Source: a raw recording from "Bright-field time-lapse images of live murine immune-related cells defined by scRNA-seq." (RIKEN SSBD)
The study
Single live mouse cells were filmed in bright field, then isolated by an automated cell picker and profiled by single-cell RNA sequencing, which gave each cell its type. One set covers three cell lines (T cell, leukemia, hematopoietic progenitor); the other covers primary CD4+ T, CD8+ T and B cells from blood.

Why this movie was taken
It is one recording of many, made so that the appearance of live cells over time can be paired with a sequencing-defined type. This cell was assigned to the T cell line; the three lines were imaged as a mixture (inferred from the file name). Greyscale transmitted light, Nikon Ti2-E inverted microscope, 20x objective, one focal plane, no reporter: brightness is optical contrast and depends on focus. 30 frames, 1 min apart, 0 to 29 min. The field is a 32 x 32 µm crop, enlarged 4x (0.08 µm per pixel as shown), with fixed contrast. The crop appears to be re-centred on the cell in each frame (inferred), so travel across the dish cannot be read. Any other cell in view is of unknown type. No treatment or stimulus is recorded; medium, temperature and substrate are unknown.

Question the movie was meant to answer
What do the outline, shape and internal bright-field texture of this cell look like over 29 min, and do they change?

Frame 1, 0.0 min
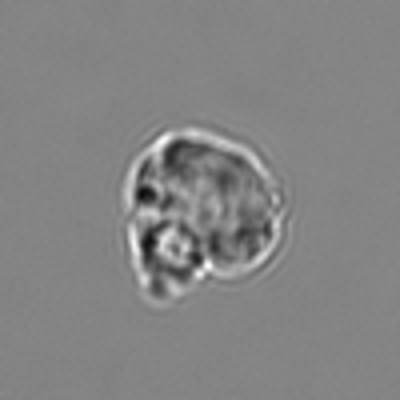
The system is a single cell of a mouse T cell line, identified by its later sequencing rather than by anything visible here. In such cells a large nucleus usually fills most of the volume, leaving a thin cytoplasm for mitochondria, vesicles and the centrosome. An actomyosin cortex beneath the membrane sets the outline: actin polymerisation pushes the front outward, while myosin contraction rounds or pinches the rear, often into an organelle-rich tail called a uropod. With no recorded stimulus, the movie probes how much this cell reshapes itself spontaneously.

At the start the cell is not a resting sphere. It spans about 13–14 µm and is divided by a sharp notch into a broad, smooth-edged lobe and a narrower one. The broad lobe's mottled, fairly even texture suggests that it holds the nucleus. The narrow lobe concentrates the strongest internal contrast, including a ring-like body of roughly 3–4 µm, probably a vacuole or vesicle cluster, with a compact dark granule nearby. This asymmetry fits a polarised cell with organelles packed toward a uropod, but one frame cannot show direction. A bleb, or a small second cell or cell fragment pressed against it, could look similar. The continuous, refractile border suggests an intact membrane.

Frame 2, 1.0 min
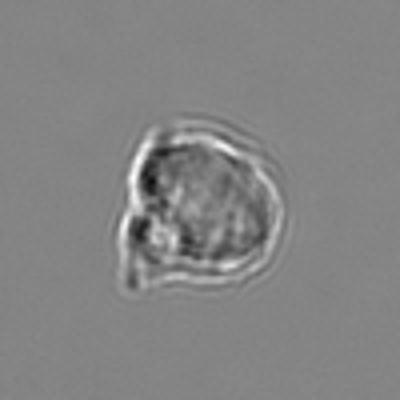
The T cell reshapes its surface and interior within a minute, so its cortex is active without any recorded stimulus. The deep notch between the lobes is gone and the broad lobe has become a rounder main body. The organelle-rich lobe has thinned to a short, narrow projection. The ring-like body is now smaller and less distinct, and lies against the main body with no border between them. This weakens the idea that the narrow lobe was a separate cell or fragment.

Where the notch was, a second, paler contour now runs about 1 µm outside the dense body and joins the base of the projection. It is probably a thin, organelle-poor sheet pushed out by actin polymerisation, or a shallow bleb lifted from the cortex; part of the doubling, especially on the opposite side, may be defocus. Cortical contraction probably drew the lobe's contents inward, while the remaining projection could be a uropod or a retraction tail.

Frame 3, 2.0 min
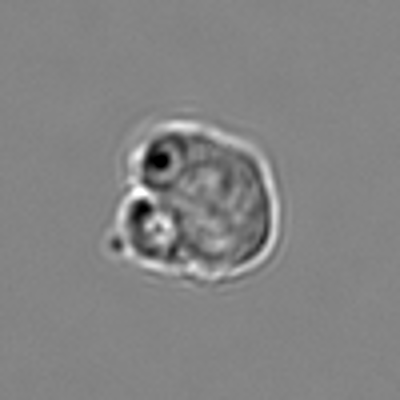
The T cell gathers itself into a more compact shape, withdrawing its thin extensions within a minute. The narrow projection is gone and the pale outer contour has been replaced by a single border, consistent with the thin sheet or bleb being drawn in or filled by cytoplasm. Such a brief projection fits a transient tail better than a stable uropod. A dark speck about 1 µm wide now touches the surface nearby; it could be the tail's remnant, a small bleb or a shed vesicle.

On the same side, the slight dip in the cortex has become a sharp cleft between two round compartments, each about 4 µm wide. One holds the bright ring-like body, distinct again; the other, where dark granular material lay before, shows a black core inside light and dark rings that fade outward. A dense granule lying off the focal plane would give that pattern, so a vacuole wall is not needed to explain it, though a small bulging bleb could surround it. Local actomyosin contraction could pinch the cleft, but rolling of the cell or a focus shift could also reveal these structures. The mottled, probably nuclear region remains on the opposite side, so the asymmetry persists.

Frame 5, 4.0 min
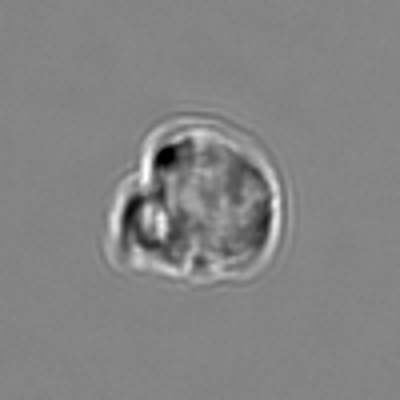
The T cell keeps remodelling its edge in several places, extending one region while withdrawing another. At 3 min, irregular ruffles pushed out from the border beside the broad lobe, and by 4 min most of them had been drawn in, leaving a small indented fold. Meanwhile a pale margin about 1–1.5 µm wide appeared along the side near the dark granule and is still there. Actin-driven protrusion probably produces this thin margin, though a shallow bleb or partial defocus of a rounded edge could look similar.

The sharp cleft opened into a shallow dip, then returned as a step beside the organelle-rich lobe, suggesting a pinch that relaxes and re-forms. The speck has merged with that lobe's pale edge, favouring a bleb or tail remnant over a shed vesicle. The ring-like body has become oval, perhaps squeezed or turned. The dark granule persists at the shoulder of the broad lobe with only a faint pale halo, as a dense body nearer the focal plane would look.

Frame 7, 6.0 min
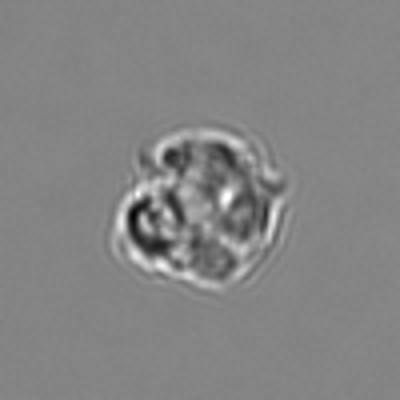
The T cell contracts unevenly and throws out small new protrusions, so its smooth broad lobe becomes angular and folded. At 5 min the pale margin has been drawn in and the notch persists. By 6 min the notch has deepened into a cleft with a small tag of material at its mouth, and a hooked projection about 2 µm long has appeared on the opposite side, with a blunt corner at the edge between them. Local actin-driven ruffling alongside myosin contraction could produce this mix; the hook could also be a small bleb.

The broad lobe's mottling has separated into patches around a bright spot. The nucleus may be indented, but folds of the overlying membrane could look the same, so that texture is a less secure nuclear marker than I first suggested. The ring-like body stays in its lobe, now bordered by a thick dark crescent. A halo reappears around the granule at 5 min and is gone at 6 min, favouring a focus effect.

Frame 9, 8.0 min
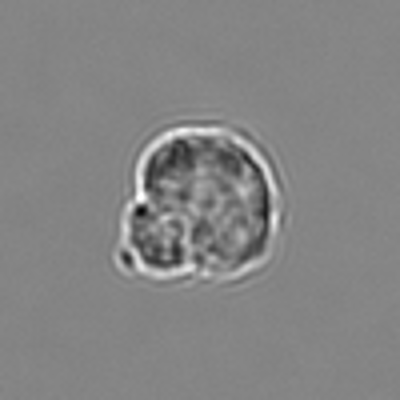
The T cell smooths its surface again, so the angular, folded state at 6 min was brief. By 7 min the hook has given way to a low rounded bulge and the cleft has narrowed, while the broad lobe's flank beside the narrow lobe is indistinct, perhaps a thin or out-of-focus margin. By 8 min that lobe has one smooth, refractile border. Actin ruffles were probably withdrawn while cortical tension rounded the surface. The patches and bright spot are replaced by finer mottling, favouring overlying folds or focus over an indented nucleus.

The narrow lobe persists, about 5 µm wide, but its ring-like body and thick crescent have faded, through organelle rearrangement or a focal shift. A compact dark spot sits just inside the notch, on the narrow lobe's side. Opposite it, a partial line now separates the lobes, reaching inward from a nick in the border. It is probably a membrane fold, but a small apposed cell is again possible. A faint bump on this lobe has sharpened into a rimmed bead about 1 µm wide, probably a bleb or tail remnant, still attached.

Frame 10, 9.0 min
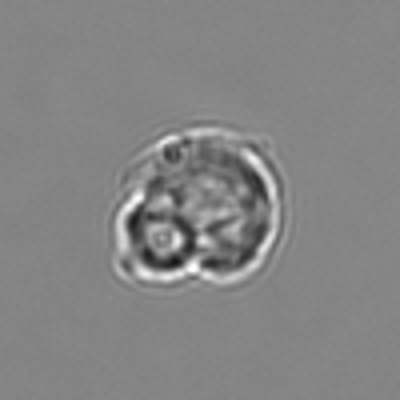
The T cell pushes thin margins out from the broad lobe again, so its smooth outline at 8 min was only a pause. A pale, organelle-poor sheet about 2 µm wide now bridges the notch beside the narrow lobe, and a fainter one bulges from the far shoulder, where the refractile border stops abruptly. Actin polymerisation probably drives these, though shallow blebs remain possible. A ringed granule of about 1.5 µm lies near the edge of the broad lobe, where the dark granule sat at 5–6 min, so it is probably the same body. The dark spot that marked the notch at 8 min lay in the narrow lobe and is probably a different one, because two such bodies were visible together at 5 min.

The nick on the opposite side has become a sharp notch, consistent with renewed cortical pinching. The ring-like body is back inside a thick dark surround, so its fading was a focus or orientation change rather than dispersal. A dark streak runs from near the notch into the broad lobe, probably a membrane fold or nuclear crease. The bead is fainter and lies in a pale fold at the narrow lobe's corner, with its dark core still visible, so it has flattened or left focus but is not gone.

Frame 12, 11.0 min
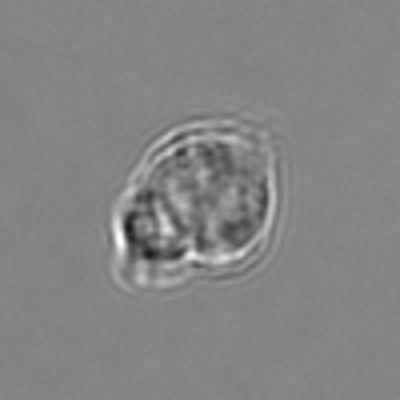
The T cell spreads a thin margin around its dense body after a brief episode of surface ruffling. At 10 min its outline is rough, with short folds at the far shoulder and the notch between the lobes obscured. By 11 min the border is smooth again and the notch is back in the dense body. Outside that body, a pale apron about 2–3 µm wide extends beyond the narrow lobe, wider than at 10 min, and second contours flank much of the broad lobe. Actin polymerisation probably drives the apron; a broad bleb is possible. The border loses contrast at both times, so defocus may account for part of the roughness and of the doubled contours. The apron covers the bead's former site, so the bead may have merged into this margin.

The ring-like body is smaller and fainter, but its organelle-rich lobe persists, so the cell's asymmetry survives the reshaping. The granule is a black core in a pale halo at 10 min and barely distinguishable at 11 min, more likely through focus or movement than loss.

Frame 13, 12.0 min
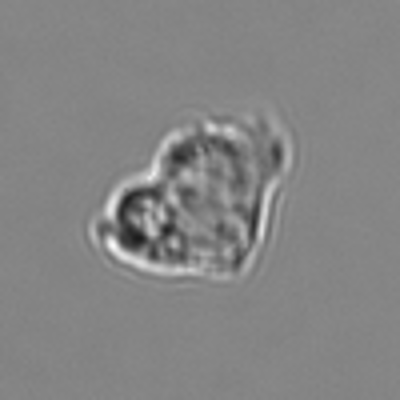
The T cell draws in the apron beside its narrow lobe and extends a new protrusion from the opposite end, so the apron was another brief margin. The narrow lobe now has a single refractile border, apart from a bleb-like knob about 1.5 µm wide at its tip. From the far shoulder of the broad lobe, a pale, blurred fan reaches about 3 µm outward and holds a dark patch at its edge. Actin polymerisation probably drives this ruffle, which seems partly out of focus, perhaps lifted off the focal plane.

The notch has moved too: the 11 min cleft is smoothed over, while the opposite side is sharply indented and the broad lobe has become angular. Cortical contraction may have shifted, though rolling could also swap the visible notch. The organelle-rich lobe now shows a dark rim about 4–5 µm across around bright granular contents, favouring a vesicle cluster over one vacuole. With the protrusion opposite it, the layout fits a front and a uropod, but travel is needed to confirm that.

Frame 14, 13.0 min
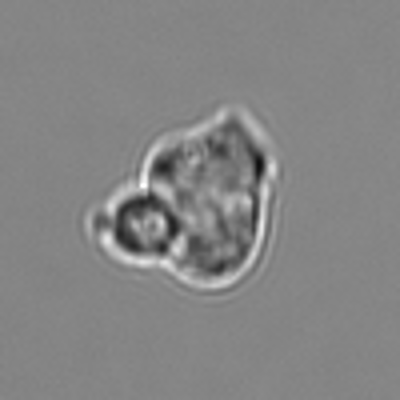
The T cell consolidates its far-end protrusion and pinches the narrow lobe from both sides. The blurred fan is now a blunt, pointed corner with one border, continuous with the broad lobe's grey contents; cytoplasm probably filled the ruffle as its thin edge withdrew, although settling into focus would also sharpen it. The dark patch stays beneath that edge, while the indentation next to it has nearly straightened and the angular lower end has rounded, as cortical tension would do.

Indentations on both flanks now form a neck about 6 µm wide, consistent with actomyosin constriction at the lobe's base. The dark rim has become an almost closed ring about 5 µm across, enclosing a small ringed body and a bright spot, which still favours several vesicles. Bright wedges along its inner side make the lobe look nearly self-contained, so a small apposed or engulfed cell deserves renewed consideration. The knob persists at the tip, supporting a uropod-like end without proving one.

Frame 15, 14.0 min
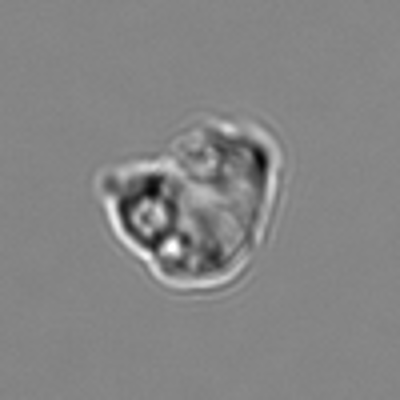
The T cell relaxes the pinch at its narrow lobe and moves its surface activity to the flank beside it. The neck has widened from about 6 to 8 µm, and the round lobe has become a wedge broadly continuous with the body. Local myosin tension probably eased, letting cytoplasm spread back through the base, though rolling could also widen the profile. This weakens the small-cell idea raised at 13 min: a separate apposed cell should have kept its own round outline.

The pointed far end has rounded off. Next to it, the smooth, refractile border has given way to a pale, crumpled patch about 4 µm across with a faint edge, probably an actin-driven ruffle or a fold lying over the body. The dark patch persists beneath the far shoulder.

The dark ring around the small ringed body stays close to 5 µm across although the lobe's outline has changed, so its size seems to follow the ringed body more than the lobe. A bright spot stands out at its base where a bright wedge lay, perhaps a refractile vesicle or droplet brought into focus. The knob stays at the lobe's corner, so polarity survives.

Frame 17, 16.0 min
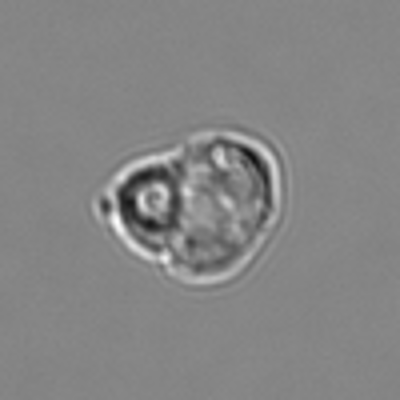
The T cell goes from a crumpled surface to a smooth, rounded one over two minutes, keeping its organelle-rich end. At 15 min the crumpled patch has filled in the dip beside the narrow lobe, straight streaks cross the broad lobe, and a pale margin doubles its far flank. By 16 min the margin and all but a short streak are gone, and one refractile border encloses finely mottled contents. The streaks were probably folds of slack membrane, smoothed as ruffles withdrew and cortical tension spread evenly.

Where the patch lay, a ringed bright body about 1.5 µm wide appears at 15 min and dims by 16 min. It may be the shoulder granule at another focal height, or a ruffle that closed around fluid as a macropinosome, an uptake route T cells are known to use (PMC9630563).

Shallow nicks reappear on both flanks, but the base between them remains about 9 µm wide, so any renewed constriction is mild. The knob stands out as a dark-cored bead at the tip. It has stayed in view since 12 min, whereas blebs usually retract within 1–2 min (PMC4632591), so a durable tail remnant is now more likely.

The dark ring, still about 5 µm across, is nearly concentric around the 2–3 µm ringed body, which could be one large vacuole or engulfed body, or a refractile body with its optical shadow. The 14 min bright spot shrank within a minute, so a durable droplet is less likely than a fold or focus effect.

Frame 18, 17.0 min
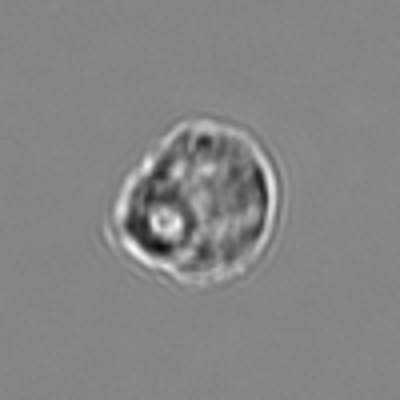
The T cell draws its narrow lobe back into the main body, becoming more compact while keeping its organelle-rich side. Its long axis shortens only slightly, from about 15 to 14 µm, while it widens to about 12 µm. The nicks are reduced to shallow dips and the lobe's base is broad, so cytoplasm probably flowed back as constriction relaxed. The ringed body also swings about 35° around the cell's centre within the minute, so the cell has turned or its contents have shifted; rolling could foreshorten the lobe too.

The bead at the tip is no longer distinct; only a faint pale arc remains nearby, suggesting retraction or movement out of focus. The surface is not fully quiet: the border opposite the lobe's flank is lightly crumpled, and faint streaks cross the broad region, probably new membrane folds. A small dark granule comes into view beneath the broad lobe's shoulder.

The ringed body, still about 2.5–3 µm wide, is brighter, but its dark surround has lost its near-circular form and is thickest toward the outer edge. That weakens the idea of one 5 µm vacuole or engulfed body. The smaller body is more likely the durable structure, surrounded by cytoplasm and optical shadow that vary with lobe shape.

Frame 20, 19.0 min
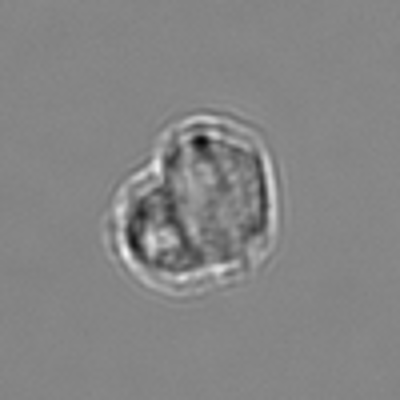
The T cell stays compact and smooth at 18 min, about 14 by 12 µm, then divides into two lobes again within a minute, so the compaction at 17 min was a pause. At 18 min it has a broken refractile border and its ringed body is sharply defined. By 19 min a deep notch cuts one flank, and a dark line runs inward from it along the base of the narrow lobe. Renewed actomyosin pinching, with membrane folding at the cleft, could produce this, though rolling might bring an existing fold into profile.

A pale margin about 1–1.5 µm wide now surrounds much of the dense body, with a wider pocket at the broad lobe's corner. The pocket is probably a new actin-driven protrusion or shallow bleb. Elsewhere, defocus probably contributes to the doubled contour, because the ringed body blurs into an irregular bright patch and the broad lobe's mottling becomes finer, as at 8 min. Loss of that body is therefore unlikely. The small granule beneath the broad lobe's shoulder is black and compact in both frames, about 8 µm from the ringed body, suggesting a durable granule rather than a passing fold. The dark band along the far flank is separate from it.

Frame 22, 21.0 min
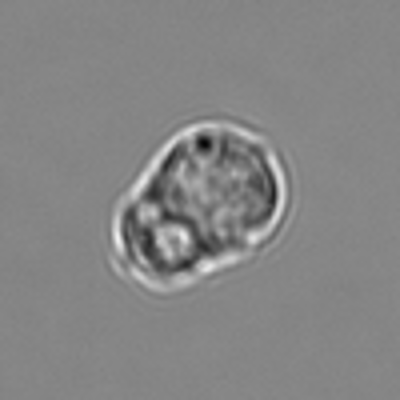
The T cell reabsorbs its corner pocket and relaxes the deep notch, changing from a two-lobed outline to a smooth wedge. At 20 min the pocket has been absorbed into a rounded broad lobe and the notch is already shallower, while a small cleft indents the opposite flank, leaving a waist. By 21 min the first flank is nearly straight and the opposite cleft has opened into a slight dip. Easing actomyosin tension probably let cytoplasm spread through the waist, though rolling could contribute. The doubled contour has mostly gone, which fits withdrawal of thin margins or better focus; a faint arc remains outside the narrow lobe's tip.

The ringed body is distinct again, about 3 µm wide inside a thick dark surround, confirming that its blurring at 19 min was not loss. A bright body under 2 µm wide appears beside it, perhaps a vesicle brought into focus. The dark granule stays beneath the far shoulder, so internal polarity outlasts another cycle of pinching and release.

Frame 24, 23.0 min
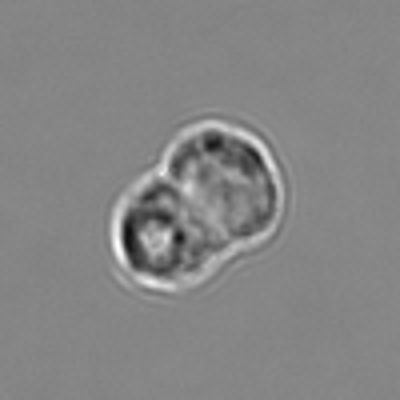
The T cell lengthens and re-forms its waist after another brief margin, so pinching recurs between the same two compartments. Its body is now about 16 by 11 µm, against 15 by 12 µm at 19 min, a longer and narrower form than it held in the first minutes. At 22 min a pale margin about 1 µm wide runs along one flank and over the broad lobe, and a small pocket juts from the narrow lobe's tip. By 23 min both are gone, leaving one refractile border. Actin-driven protrusion and withdrawal could explain this, with defocus adding to the doubled contour.

The flank that had nearly straightened by 21 min dips at 22 min, then sharpens into a notch opposite a shallower dip. The base between them is still about 8–9 µm wide, so any actomyosin constriction is partial; nothing here shows the lobe being cut off.

The ringed body lengthens to an oval at 22 min and is more compact at 23 min, consistent with squeezing or turning. A dark arc now caps a pale area near the earlier bright body's site, perhaps the same vesicle at another focus. The granule beneath the broad lobe's shoulder persists, so internal polarity still outlasts surface remodelling.

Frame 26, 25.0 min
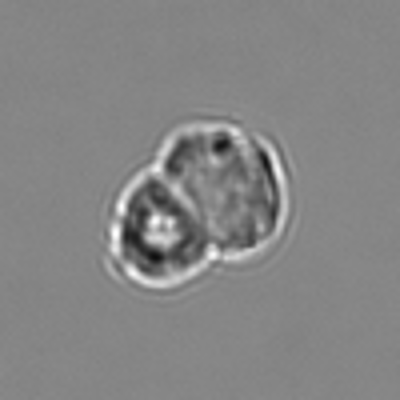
The T cell tightens its waist from both flanks while a cap of cytoplasm partly separates along the far side of its broad lobe. At 24 min the shallower dip becomes a sharp notch opposite the existing one. By 25 min a pale seam runs between the two notches, with a bright bead at one end. The base is still about 8 µm wide, so the pinch probably folds the surface more than it narrows the cell. A dividing or apposed pair could also give such a seam, but the repeated relaxation of this waist argues against both.

The border breaks at the far shoulder at 24 min, and by 25 min a crescent about 7 µm long lies along that flank, with a dark band inside. A bleb or folded ruffle is likely; its contents are denser than in the earlier pale margins.

The ringed body sharpens into a tilted oval, then breaks into bright spots, more likely through turning or focus than disassembly. The granule persists near the shoulder, so internal polarity holds.

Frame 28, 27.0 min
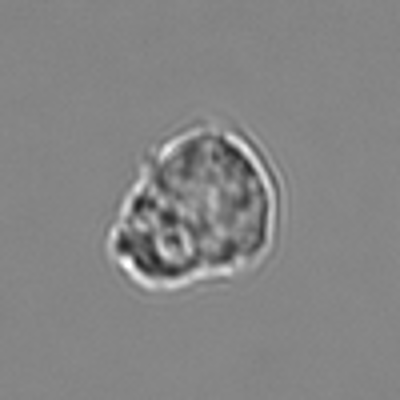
The T cell merges its two lobes again, first reabsorbing the cap along its broad side and then releasing the waist one flank at a time. Its long axis shortens from about 16 µm at 25 min to 15 µm. By 26 min one smooth border encloses the crescent, as a refilled bleb or flattened ruffle would look, and the bead-marked notch has nearly straightened while the opposite one persists. By 27 min that second notch is only a small step with a faint tag, and the seam is gone. Easing cortical tension probably let the surface fold open, though rolling could contribute. Loss of the seam without separation further weakens the dividing or apposed-pair reading.

At 27 min a dark-cored knob juts from the narrow lobe's outer corner. Beads sat at this end at 8 and 12–16 min, so it is probably a lasting tail remnant back in view, though a fresh bleb is possible. The ringed body, still irregular at 26 min, is a clear ring about 3 µm wide again, so it had not disassembled. The granule near the shoulder, distinct at 26 min, cannot now be picked out from the coarser mottling, through focus or movement, so it is a weaker polarity marker than I suggested.

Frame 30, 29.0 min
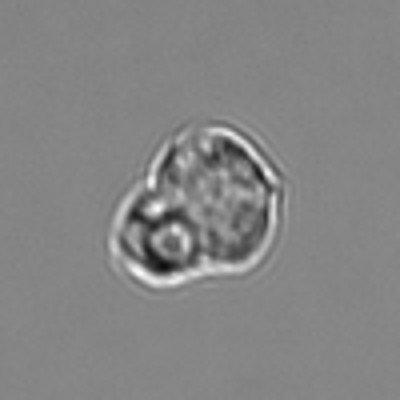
The T cell pinches its waist again and partly releases it, so the movie ends with the waist half open. At 28 min both flanks are notched, with a bead again at one notch; by 29 min that side is a shallow dip while the other keeps a sharp step. The base stays about 8 µm wide, again suggesting partial actomyosin constriction, though rolling could alter the profile. The knob is nearly flush with the surface at 28 min and out of sight by 29 min, through retraction or focus. A small angular kink then breaks the broad lobe's far flank, probably a new fold or ruffle.

The ringed body, about 3 µm wide, stays sharp within a thick dark surround. The smaller bright body beside it reappears ringed at 28 min, then as a bright spot, supporting several vesicles or vacuoles. A dark granule near the shoulder is conspicuous only at 28 min.

Over 29 min, the surface remodels within minutes, while the organelle-rich lobe endures: the ringed body stays 3–4 µm off centre, always on the same side of the cell. That suggests lasting internal asymmetry, but without travel data it does not establish migratory polarity.

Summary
The cell behaves as a restless T cell whose surface changes within minutes while its organelle-rich lobe persists. An actomyosin cortex is known to shape such cells; here actin-driven protrusion and myosin contraction are inferred.

The cell starts two-lobed but compact (0 min), the narrow lobe holding a ring-like body. It draws in a narrow projection by 2 min, becomes angular and folded at 6 min, and is smooth by 8 min. A pale apron spreads at 11 min. At 12–13 min a protrusion at the opposite end blunts into a corner as the waist narrows to about 6 µm, and the cell spans up to 17 µm. The waist widens at 14 min and the cell is compact by 17–18 min. A notch returns at 19 min and relaxes by 21 min while the cell lengthens; both flanks are pinched at 23–25 min, ease by 27 min and notch again at 28 min. A side cap forms by 25 min and is reabsorbed by 26 min. At 29 min the cell is still two-lobed, with one notch easing. Rolling and focus could explain some changes, and no division or lasting separation is seen.

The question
The outline changes repeatedly, and the cell tends to become longer. It is nearly as wide as long at 0–4 min (length-to-width ratio 1.05–1.1), longest for its width at 21–25 min (1.4–1.5, about 16 by 11 µm) and still 1.3 at the end, with a compact pause at 17–18 min. Its projected area varies by only about 4%, so it redistributes its contents rather than swelling. A refractile border encloses it for most of the movie, sometimes broken, doubled or flanked by pale margins.

Internally, a broad, mottled, probably nuclear region and a contrast-rich narrow lobe persist. The ring-like body, about 3 µm wide, blurs and returns (8–9, 19–21, 25–27 min) but stays 3–4 µm off centre within one 65° sector, so the cell does not spin in the image plane. A dark granule is not fixed relative to it: the two lie about 5–6 µm apart at 2–6 min and 8–9 µm apart at 19–26 min. It is lost from view around 11–16 min, so it is probably, not certainly, one granule.

The movie answers clearly for outline and shape, but only partly for texture, because one focal plane cannot separate reorganisation from rolling about the long axis or defocus. Three other cells of this line filmed the same way also ruffle or dent by the minute, but none shows a comparable ring-bearing lobe, so that feature may be particular to this cell.

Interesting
1. The ringed body reappears in the narrow lobe through to 29 min. It could be a large vacuole, an endolysosome or engulfed material; its dark surround keeps a steady width of about 5 µm in the sharp frames, which suits an optical shadow better than a second membrane. I am fairly confident that it persists, but not of its identity. Z-stacks with LysoTracker, a fluid-phase dextran and a membrane dye would help distinguish these.

2. The waist tightens and relaxes at roughly the same place between the lobes (13–14, 19–21, 23–27, 28–29 min). This could reflect recurrent cortical contraction beside the nucleus, or a fixed fold turning into view. My confidence in contraction is moderate. Imaging myosin light chain and a nuclear dye every few seconds in 3D, with and without blebbistatin or a ROCK inhibitor, would test it.

3. Small dark-cored knobs recur at the narrow lobe's tip (2, 8–9, 12–16, 27–28 min). One stays for at least four minutes, longer than the 1–2 min of usual bleb retraction (PMC4632591), so a lasting tail remnant is likelier than a series of blebs. Organelles clustered toward that end also suit a uropod: unstimulated naive T cells spread theirs around the nucleus, while migrating ones gather endolysosomes at the rear (PMC13503823). My confidence in a uropod is low, because margins and ruffles form on the flanks too and re-centring hides travel. Uncropped tracking with F-actin, centrosome and ERM or CD44 markers would show whether this lobe trails.

